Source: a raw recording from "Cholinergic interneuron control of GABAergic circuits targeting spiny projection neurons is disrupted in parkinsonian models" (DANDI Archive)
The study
The authors ask how striatal cholinergic interneurons, which release acetylcholine, control GABAergic circuits targeting spiny projection neurons, and compare healthy mice with Parkinson's disease models.

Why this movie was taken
It is one of many repeated trials, from several fields, slices and mice, collected to compare electrically evoked acetylcholine release in control and Parkinson's-model mice. This is a Parkinson's-model male (C57BL/6; keyword "dopamine depletion"), mouse 1, slice 4, field 1, trial 1. A live 280 µm sagittal slice is imaged by two-photon microscopy. GRAB-ACh3.0 is a membrane sensor that brightens on binding extracellular acetylcholine. Left: fluorescence, fixed contrast. Right: dF/F against the 3 s before the pulse, from -20% (black) to +150% (white). One electrical pulse is logged at 4.95 s, from a bipolar electrode outside the field. The clip runs 0 to 11.82 s, 231 frames, about 0.05 s apart. The field is a disc 50 µm across (0.13 µm raw pixels, enlarged 3x); black corners and central dot are unscanned. Fine flicker is photon noise. Frames are smoothed over 3 frames and in space, more strongly on the right, blurring onset and fine detail. Motion and bleaching are uncorrected. Any drug in this trial is not stated in the text available.

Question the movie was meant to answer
Does the acetylcholine sensor signal change around a single electrical pulse and, if so, when, where, how much and for how long?

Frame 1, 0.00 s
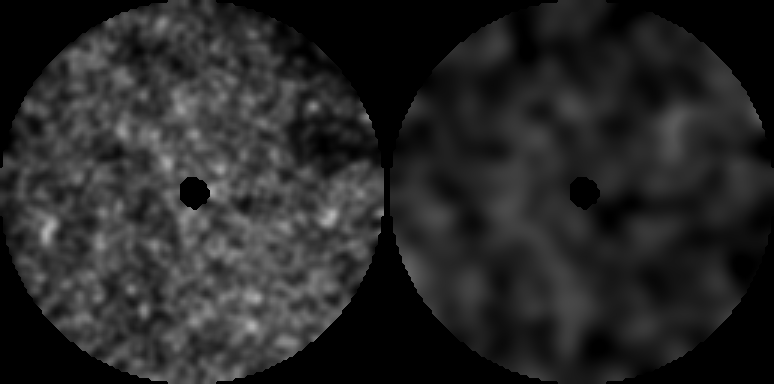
Striatal neuropil at rest fills this field: a dense felt of fine membranes carrying GRAB-ACh3.0, whose fluorescence reports acetylcholine outside the cells. In the striatum, most of this transmitter comes from cholinergic interneurons, a small fraction of the neurons, whose axons branch into a dense plexus of varicosities (PMC8878708), so almost any 50 µm patch should lie within reach of release sites. These cells typically fire spontaneously even in slices, while acetylcholinesterase normally clears each release quickly, so the resting signal may include some tonic acetylcholine. The single pulse should depolarise local axons, open their calcium channels and trigger vesicle release. The test is how large and lasting that release is in this Parkinson's-model tissue. Dopamine loss would be expected to relieve D2-receptor inhibition of cholinergic interneurons, yet other models report higher, lower or unchanged cholinergic output (PMC11578179).

Now, almost 5 s before the pulse, the sensor is close to baseline, with weak, patchy fluctuations that one photon-limited frame cannot distinguish from spontaneous release. The sensor-bearing membrane is spread through the field, except for a dim pocket roughly 10 µm wide near its edge and a second dim area beside it at the rim. These are probably unlabelled cell bodies or small vessels, where little sensor is available to report acetylcholine.

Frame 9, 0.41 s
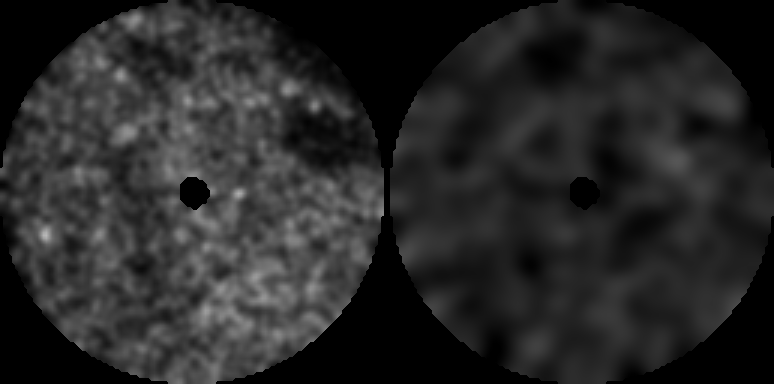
The striatal neuropil stays at rest: over these 0.4 s, GRAB-ACh3.0 reports no coordinated rise in acetylcholine. dF/F remains near zero across the field, and its faint patches shift or fade within a few frames. One small patch beside the dim pocket persists from 0.36 to 0.41 s, but the three-frame smoothing makes neighbouring frames share photons, so this is not good evidence for release from a local axon.

A flat signal does not mean the cholinergic axons are silent. Steady firing balanced by acetylcholinesterase would be absorbed into the baseline, and dF/F reports only departures from it. What the record does argue against is a large synchronous burst from many cholinergic axons in this brief window. The dim pocket keeps its place and outline, so it is a real structure with little sensor, and the tissue is holding still enough for a later rise to be read as a change in acetylcholine.

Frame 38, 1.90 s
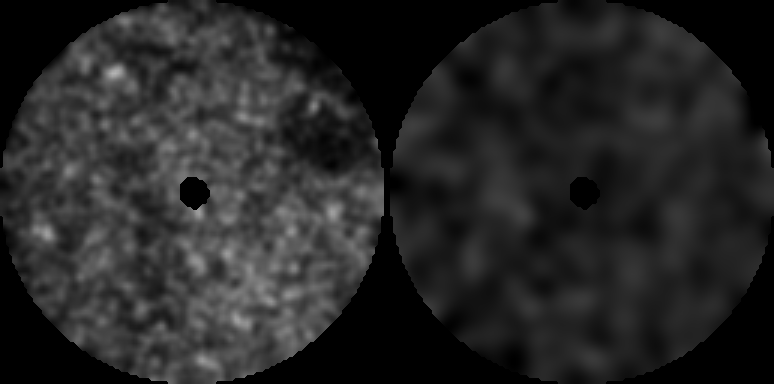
The striatal neuropil holds near its resting acetylcholine level for another 1.5 s, with no coordinated surge in GRAB-ACh3.0 across the field. Faint patches still appear, such as one of about 20% dF/F near the centre at 0.93 s, but it has sunk into the flicker within about 0.1 s. The patches keep no memory beyond the frames that smoothing makes share photons, which is how photon noise behaves; a sizeable release should fade over as long as the sensor takes to let go of acetylcholine. Very small release events could still be hidden.

These moments precede the 3 s reference window, and average fluorescence runs about 2% above it, sinking slowly from about 4% in the first frames. That gradual loss is probably bleaching, since recordings from other slices, control and model, show it too, although a slow fall in tonic acetylcholine would look the same. Cholinergic interneurons may still be firing, probably out of step with one another. Dopamine loss, if present here, has not produced visible field-wide spontaneous surges so far.

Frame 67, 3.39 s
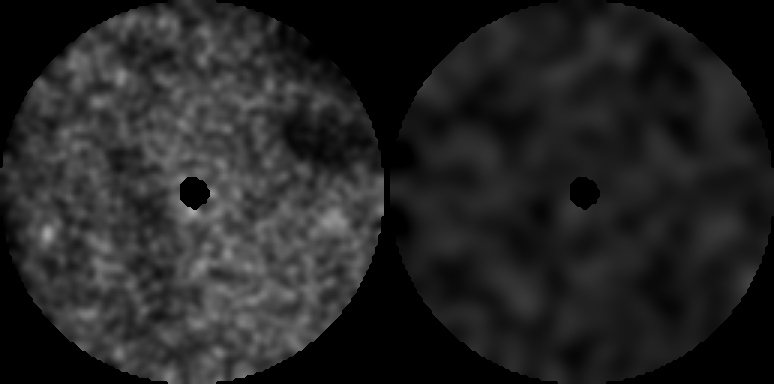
The striatal neuropil remains at rest, with no surge in GRAB-ACh3.0 signal, so these 1.5 s show no sign of synchronous release from the cholinergic axons. Almost all of this interval lies inside the 3 s reference window, so an average dF/F near zero is partly built in. The more useful evidence is that nothing rises and fades within it: the only field-wide trend is a gentle loss of about 1% of fluorescence per second, as in other control and model recordings and probably bleaching. Weak patches, such as those near the dim pocket from 2.16 to 2.88 s, change place and shape between samples. Sparse sensor in the dim tissue bordering the pocket exaggerates photon noise when the signal is divided by baseline.

A small bright spot near the field edge opposite the pocket recurs in raw fluorescence, without a matching sustained rise in dF/F. It is probably sensor-rich membrane, perhaps from a strongly expressing process, rather than a site of ongoing extra release. Steady, unsynchronised acetylcholine release could still be hidden in this baseline.

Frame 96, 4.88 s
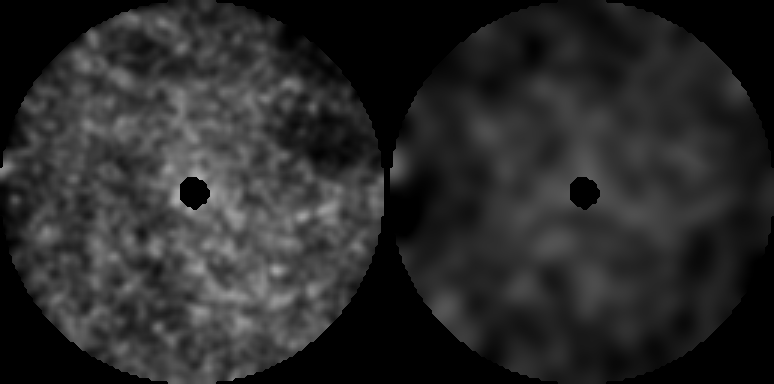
The striatal neuropil stays at resting acetylcholine until 4.83 s. By 4.88 s, GRAB-ACh3.0 has brightened together across most of the central field, where dF/F averages just under 20%, with no change along the rim. Unlike the earlier drifting patches, this rise is broad and coherent, with a faint counterpart in raw fluorescence.

It is probably the first trace of evoked release: although labelled before the 4.95 s pulse, this frame is averaged with its neighbours, so light from the pulse frame can leak back into it. A spontaneous synchronous burst cannot yet be excluded. The likely sequence is that the pulse fires local axons, calcium enters their varicosities, and vesicles release acetylcholine at many scattered sites, raising the signal over a wide area. The centre-weighted pattern need not mark a release hotspot; points scanned at different moments around the pulse could also produce it.

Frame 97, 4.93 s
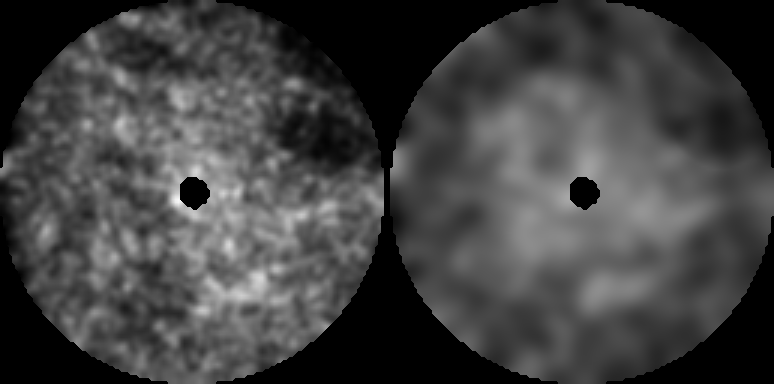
Cholinergic axons within this patch are probably releasing acetylcholine together in response to the pulse. In one frame GRAB-ACh3.0 brightens steeply, from just under 20% to about 60% dF/F through the centre and from zero to about 20% along the rim. Membranes also brighten in raw fluorescence without shifting position, so sensor binding explains this better than movement. The rise tracks the 4.95 s pulse, given three-frame smoothing, making a chance spontaneous burst much less likely.

Even without hydrolysis, acetylcholine would diffuse only about 7 µm in 50 ms (using the diffusion and tortuosity values in PMC8878708), so a signal this broad argues for many release sites inside the field rather than spread from outside. Release is outrunning acetylcholinesterase, at least briefly. The signal weakens evenly from centre to rim, which fits a scan that reached the centre after the pulse and the edge before it. The same centre-first pattern appears in other fields, slices and mice, including controls, so it need not mean fewer active axons at the rim. The sensor-poor pocket lags too, but its signal is too weak to interpret.

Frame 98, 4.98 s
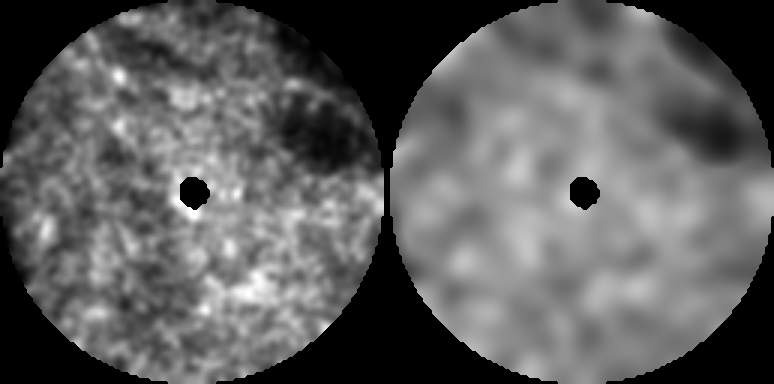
Acetylcholine now reaches sensor-bearing membranes almost throughout this striatal patch. In one 0.05 s step the rim largely catches up with the centre, from about 20% to about 60% dF/F, while the centre reaches about 85%; most of the neuropil lies between 50 and 90%, averaging 71%. This supports reading the earlier weak rim as scan timing around the pulse rather than fewer active axons there. Many cholinergic varicosities have probably released within milliseconds of the shock, close enough together for their transmitter to overlap. The sensor has brightened within about a frame or two of the pulse, and because smoothing stretches the rise, the continuing climb need not mean continuing release.

Brighter patches of about 100% dF/F may mark clustered release sites, but noise could produce them too. In the sensor-poor pocket the light barely changes while its surroundings brighten. Its low dF/F is partly exaggerated because dim areas are damped, but the raw light there gains far less than in the neuropil. That argues against a stimulus flash and ties the rise to sensor-bearing membrane.

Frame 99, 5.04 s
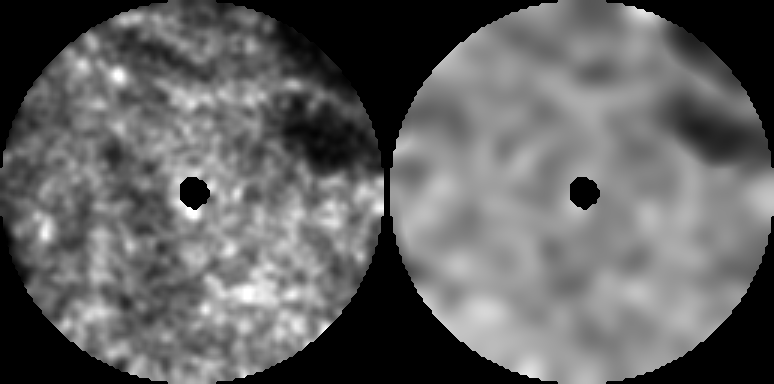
The acetylcholine response is at its peak over the patch as a whole, with GRAB-ACh3.0 averaging about 75% dF/F, but the peak is not simultaneous. The centre has already fallen from about 85% to 75%, while the rim is still climbing from about 62% to 75%. The flat average is therefore not a plateau of release: it blends a centre past its peak with an edge caught earlier in its response by the scan, and three-frame smoothing rounds the top further.

Vesicle release itself has probably largely ended, since calcium entry after one action potential lasts only milliseconds. The glow would then reflect sensor still occupied, while acetylcholinesterase is probably already removing free transmitter. In other work, muscarinic autoreceptors also restrain further release, and M4 autoreceptor function is reduced after dopamine lesion (PMC11578179), but a single pulse shows nothing of that here.

A patch near the rim away from the sensor-poor pocket reaches about 120%, half as high again as the field average, and was already bright one frame before. The frames share photons, so a release hotspot remains unproven.

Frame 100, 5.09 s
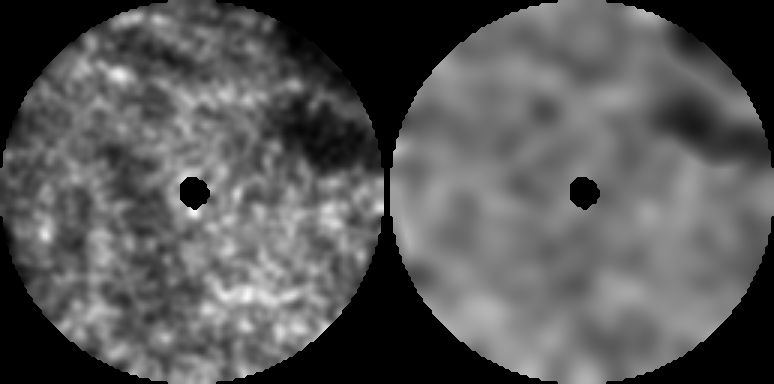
Acetylcholine is past its peak everywhere in the patch. About 0.14 s after the pulse, GRAB-ACh3.0 slips from an average of about 75% to 61% dF/F, with the rim now falling along with the centre. The drop spans many neighbouring areas at once, unlike the drifting noise patches at rest. Bleaching should be too slow to cause it, and the membranes hold their positions.

Acetylcholinesterase is the likely driver: it hydrolyses free transmitter, so acetylcholine leaving the sensor is not replaced. Because unbinding takes time, the free transmitter may already be lower than the glow suggests. Nothing here shows a second wave of release.

The rim patch that reached about 120% has faded to about 90%, in step with its surroundings, so it still stands about half as high again as the field. Keeping its proportion while fading is more than a one-frame flicker would do, although these frames still share photons. Denser release, or membrane where a larger share of the light comes from responsive sensor, could both produce it.

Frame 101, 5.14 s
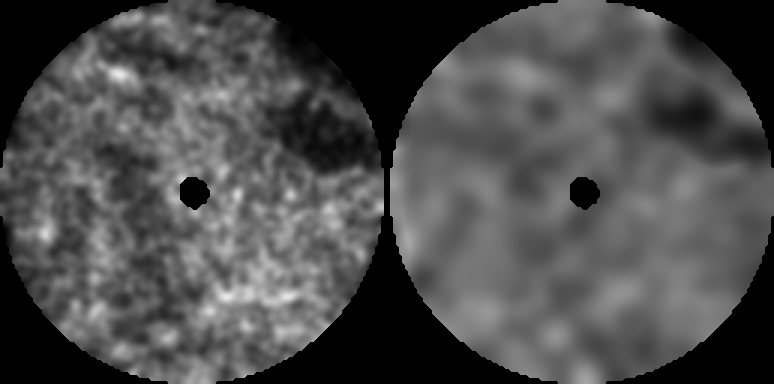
Acetylcholine clearance now shows across nearly the whole patch. About 0.19 s after the pulse, GRAB-ACh3.0 falls again, from an average of about 61% to 47% dF/F, with centre and rim dimming together. A second step down in the same direction confirms that the peak has passed, and no area visibly rekindles, so there is no sign of renewed release from the cholinergic axons.

The broad decline fits acetylcholinesterase acting throughout the neuropil; transmitter escaping from one hotspot should instead have spread outward. The signal is losing about 14 points per frame, so the sensor itself must be able to let go of acetylcholine within a few tenths of a second, though two smoothed steps cannot set a time constant.

The rim patch away from the pocket remains brighter, near 60-65%, and keeps an excess of about a third as it fades with its neighbours. That suggests a somewhat larger local response rather than longer release or clearly slower clearance.

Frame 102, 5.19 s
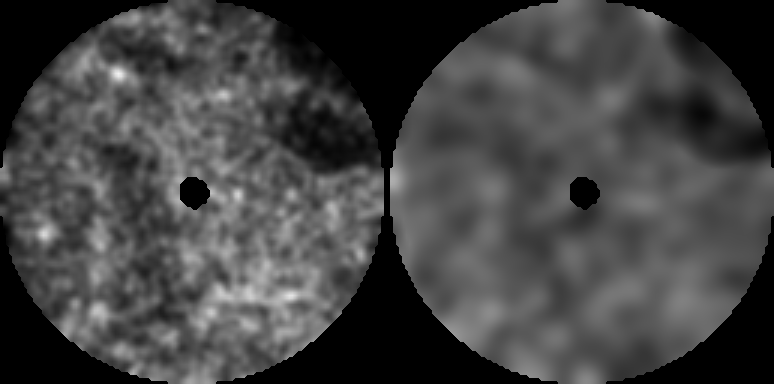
Acetylcholine keeps clearing across the striatal patch. About 0.24 s after the pulse, GRAB-ACh3.0 has dropped from an average of 47% to 36% dF/F, about half its peak. One rim sector away from the pocket stays brighter, near 50%, and it was also the strongest part of the rim at the peak. The pattern of stronger and weaker response now resembles the pattern at the peak, although these frames no longer share photons, so part of the unevenness belongs to the tissue. It may reflect uneven release, or uneven amounts of responsive sensor against unresponsive light. No area shows a sustained new rise.

Halving within about 0.23 s suggests that acetylcholinesterase is working: in other striatal slices with this sensor, a compound that inhibits the enzyme prolonged the decay after a single pulse and tripled the signal's area across pulse protocols (PMC13449880). Sensor unbinding probably still slows the visible fall, so free transmitter may be lower already.

The single trial cannot show whether dopamine loss has altered this clearance; in other dopamine-depleted slices, enzyme clearance seemed unchanged (PMC11578179).

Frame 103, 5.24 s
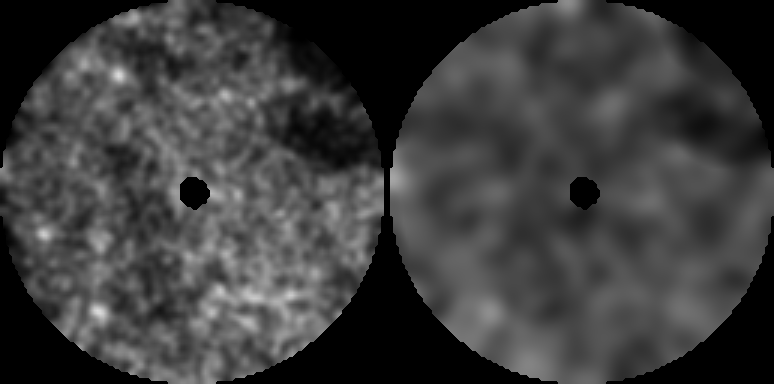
Acetylcholine is still being cleared, but the visible fall is easing. About 0.29 s after the pulse, GRAB-ACh3.0 slips from an average of 36% to 28% dF/F, a step of about 8 points against the earlier 11-14. Slowing as the signal shrinks is expected when bound acetylcholine unbinds in proportion to what remains, while acetylcholinesterase keeps free transmitter low. Small bright patches beside the pocket and near the centre are within frame-to-frame noise and give no evidence of renewed release from cholinergic axons.

The rim averages about 32% and the centre about 24%. Since the rim also rose late, a scan delay of up to one frame accounts for most of that gap, without slower clearance. One rim sector away from the pocket stays near 47%, more than the delay explains; it has led since the peak, so it probably started from a larger response.

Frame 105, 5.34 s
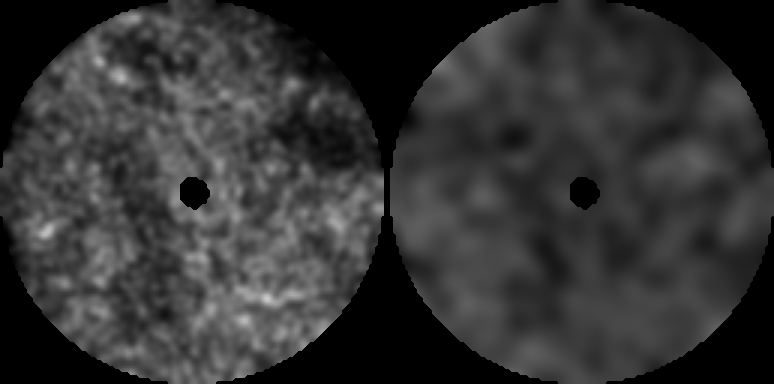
Most of the evoked acetylcholine signal is now gone. About 0.39 s after the pulse, GRAB-ACh3.0 has fallen from an average of 28% to 18% dF/F, still above rest. It has lost about 5 points per frame, which supports a decay that slows as less sensor stays occupied. The fall since 0.14 s has a time constant of about 0.2 s. That probably combines acetylcholinesterase clearance with sensor unbinding, and this trace cannot separate them.

The rim has dimmed too, to about 20% on average against 12% in the centre. That lead is somewhat larger than a one-frame scan delay gives, so slightly slower decay at the rim is possible here. Recordings from other fields and mice show no consistent difference between rim and centre, so it is not a general feature of the preparation or the scan. A patch bordering the sensor-poor pocket stays near 35-40% but changes shape, and low baseline fluorescence nearby inflates noise, so it is weak evidence for lingering release.

In other work, cholinergic interneurons can pause after synchronous activation; a dip below baseline might reveal this, but none is visible yet.

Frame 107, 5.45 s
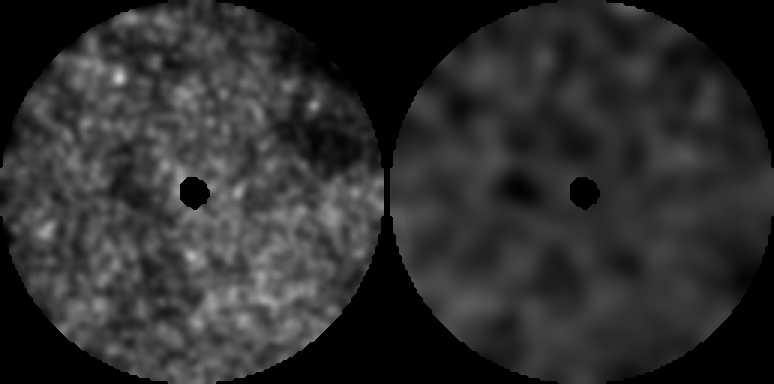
The neuropil is returning to its resting acetylcholine level. About 0.50 s after the pulse, GRAB-ACh3.0 has slipped from roughly 10-25% to 5-15% dF/F across most of the patch, losing perhaps 3-5 points per frame. This slowing is close to what a time constant near 0.2 s predicts, so clearance shows no sign of stalling or of a second release. Free transmitter has probably been near rest for some time, with the last glow coming from sensor still letting go of acetylcholine.

The rim has lost nearly all its lead, and the patch bordering the sensor-poor pocket has faded too, which weakens the case for lingering release in either place.

One small area beside the centre, away from the pocket, reads about -10 to -15%. It lies in dim neuropil and in frames that share photons, so it is probably noise; a pause of cholinergic interneurons should lower the signal more broadly.

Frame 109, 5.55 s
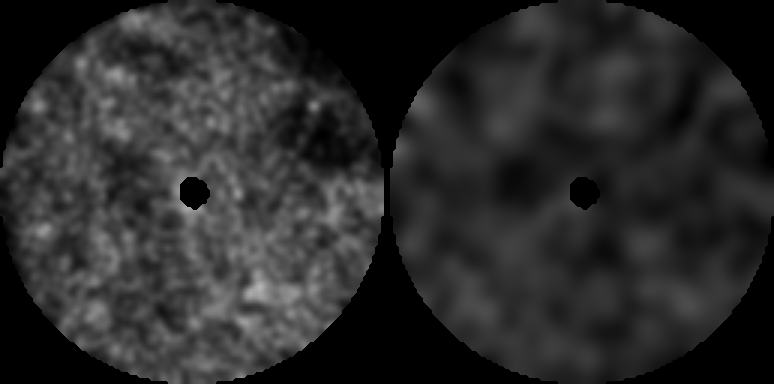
The striatal neuropil is now almost back to resting acetylcholine. About 0.60 s after the pulse, GRAB-ACh3.0 has eased from roughly 5-15% to 0-10% dF/F across most of the patch, a change close to the frame-to-frame flicker. A time constant near 0.2 s predicts about 7% here, so the last of the response still fits one fading release event, with no second one from the cholinergic axons. What remains is probably sensor still unbinding, or noise.

The low area beside the centre persists but grows shallower, to about -5 to -10%, while another low streak appears near the sensor-poor pocket. Neighbouring tissue stays at or slightly above baseline, so these scattered lows still look like noise in dim neuropil. A pause in cholinergic firing should lower tonic acetylcholine more evenly, although a small dip could be masked by the fading tail.

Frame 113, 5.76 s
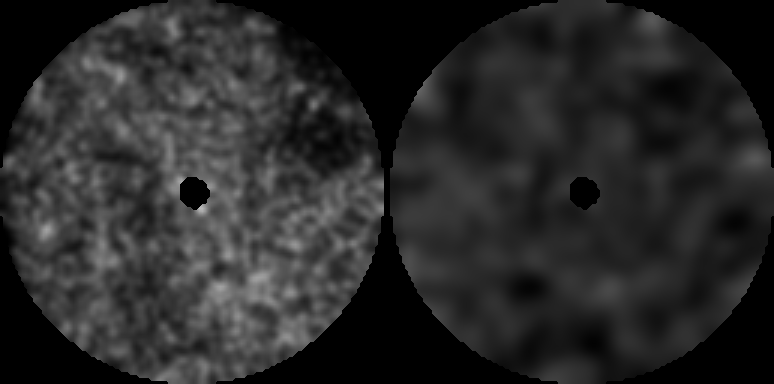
The striatal neuropil has settled close to its resting acetylcholine level. By 0.81 s after the pulse, GRAB-ACh3.0 averages about 4% dF/F across the patch, down from about 7% at 5.55 s. The fall is now slower than a single time constant near 0.2 s allows, since that would leave only 2-3%. The excess is small, but averaged over the field it stands out from rest. It may be a slower part of the same response, from sensor or transmitter that lingers; nothing rises, so it does not suggest a second release.

The low area beside the centre, noted at 5.45 s, has filled in by 5.76 s, while a new low has formed between the centre and the rim. Such wandering lows support noise over a lasting local loss of acetylcholine.

In other work, cholinergic interneurons can pause for hundreds of milliseconds, promoted by dopamine acting on D2 receptors, and this pause was absent in parkinsonian mice given chronic L-DOPA (PMC12187130), so dopamine loss might weaken a pause. No field-wide dip is visible, but if tonic acetylcholine occupies little sensor, a pause could pass unseen.

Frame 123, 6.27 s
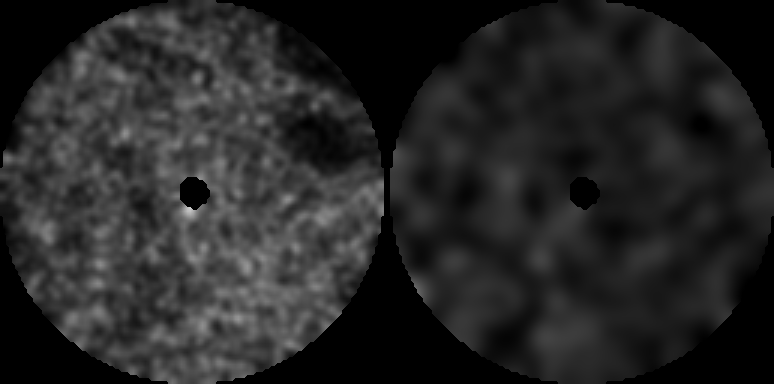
The last trace of the acetylcholine response now fades. GRAB-ACh3.0 holds at about 4-5% dF/F until 5.86 s, then eases to about zero by 6.17 s, 1.2 s after the pulse. A time constant near 0.2 s would have left about 1% by 5.9 s, so the decay has a small slower tail, worth a few points and fading over some tenths of a second. Sensor that lets go slowly, or acetylcholine lingering where it clears less readily, could produce it; a little continuing asynchronous release cannot be excluded. No second synchronous release appears.

The field touches zero at 6.12-6.17 s and reads about 1% at 6.27 s, so there is no undershoot to suggest a pause in cholinergic firing. Slow bleaching pulls the baseline down as well, which makes a small tonic change unreadable.

The low between centre and rim at 5.76 s fades, reappears and shifts among other lows within a strip of dim neuropil. Sparse sensor there amplifies photon noise, so no site shows lasting local loss of acetylcholine.

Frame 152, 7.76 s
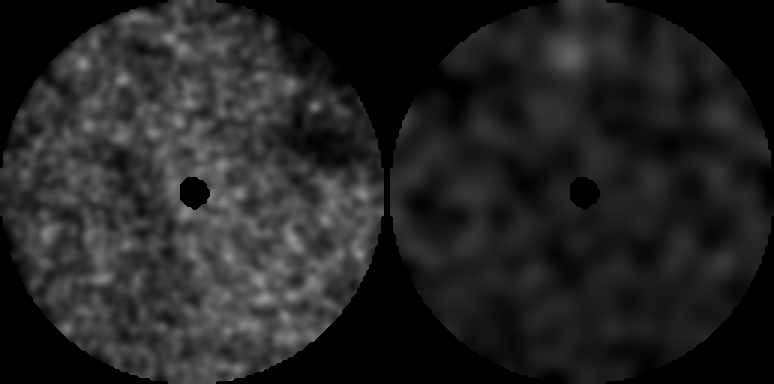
The striatal neuropil remains at about its resting acetylcholine level up to 2.81 s after the pulse. GRAB-ACh3.0 averages 1-2% below zero, with no coordinated rise. In other work, cholinergic interneurons can fire a rebound after a pause; none large and synchronous enough to raise acetylcholine across this patch appears. The slight deficit fits the slow loss of fluorescence already running before the pulse, also seen in control slices, so bleaching explains it better than reduced tonic release.

At 7.76 s, one patch a few micrometres wide near the rim reaches roughly 40%, above the usual flicker. A small spontaneous release from a local varicosity could do this, but so could photon noise. A fade at the pace of the evoked response would favour release; a rise and fall as brief as the smoothing itself would favour noise.

The bright membrane spot opposite the pocket recurs in raw fluorescence from 6.53 to 7.50 s without a sustained dF/F rise, supporting sensor-rich membrane over ongoing extra release.

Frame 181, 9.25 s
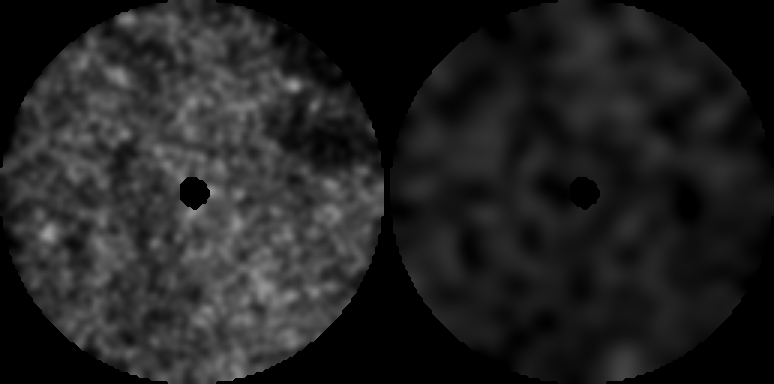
The striatal neuropil stays at about its resting acetylcholine level up to 4.30 s after the pulse, with GRAB-ACh3.0 averaging 2-3% below zero. No synchronous release or rebound stands out. The deficit is about one point deeper than over the previous interval, a gradual slide that fits continued bleaching rather than a distinct pause, so the single evoked response has left no clear lasting change in acetylcholine. The pocket holds its place, so drift is not hiding one.

The patch near the rim at 7.76 s falls from about 40% to 8% within 0.1 s and is gone by 8.02 s. A release fading like the evoked response would have kept about 60% of its height over that 0.1 s, so noise is the likelier source, though a very small, quickly diluted release is not excluded. Other brief patches appear at different rim sites at 8.74, 8.99 and 9.25 s, and a rim sector reads low only at 8.27 s. Such scattered highs and lows make noise likelier still, and the flicker is stronger at the rim, where smoothing has fewer neighbouring pixels to average.

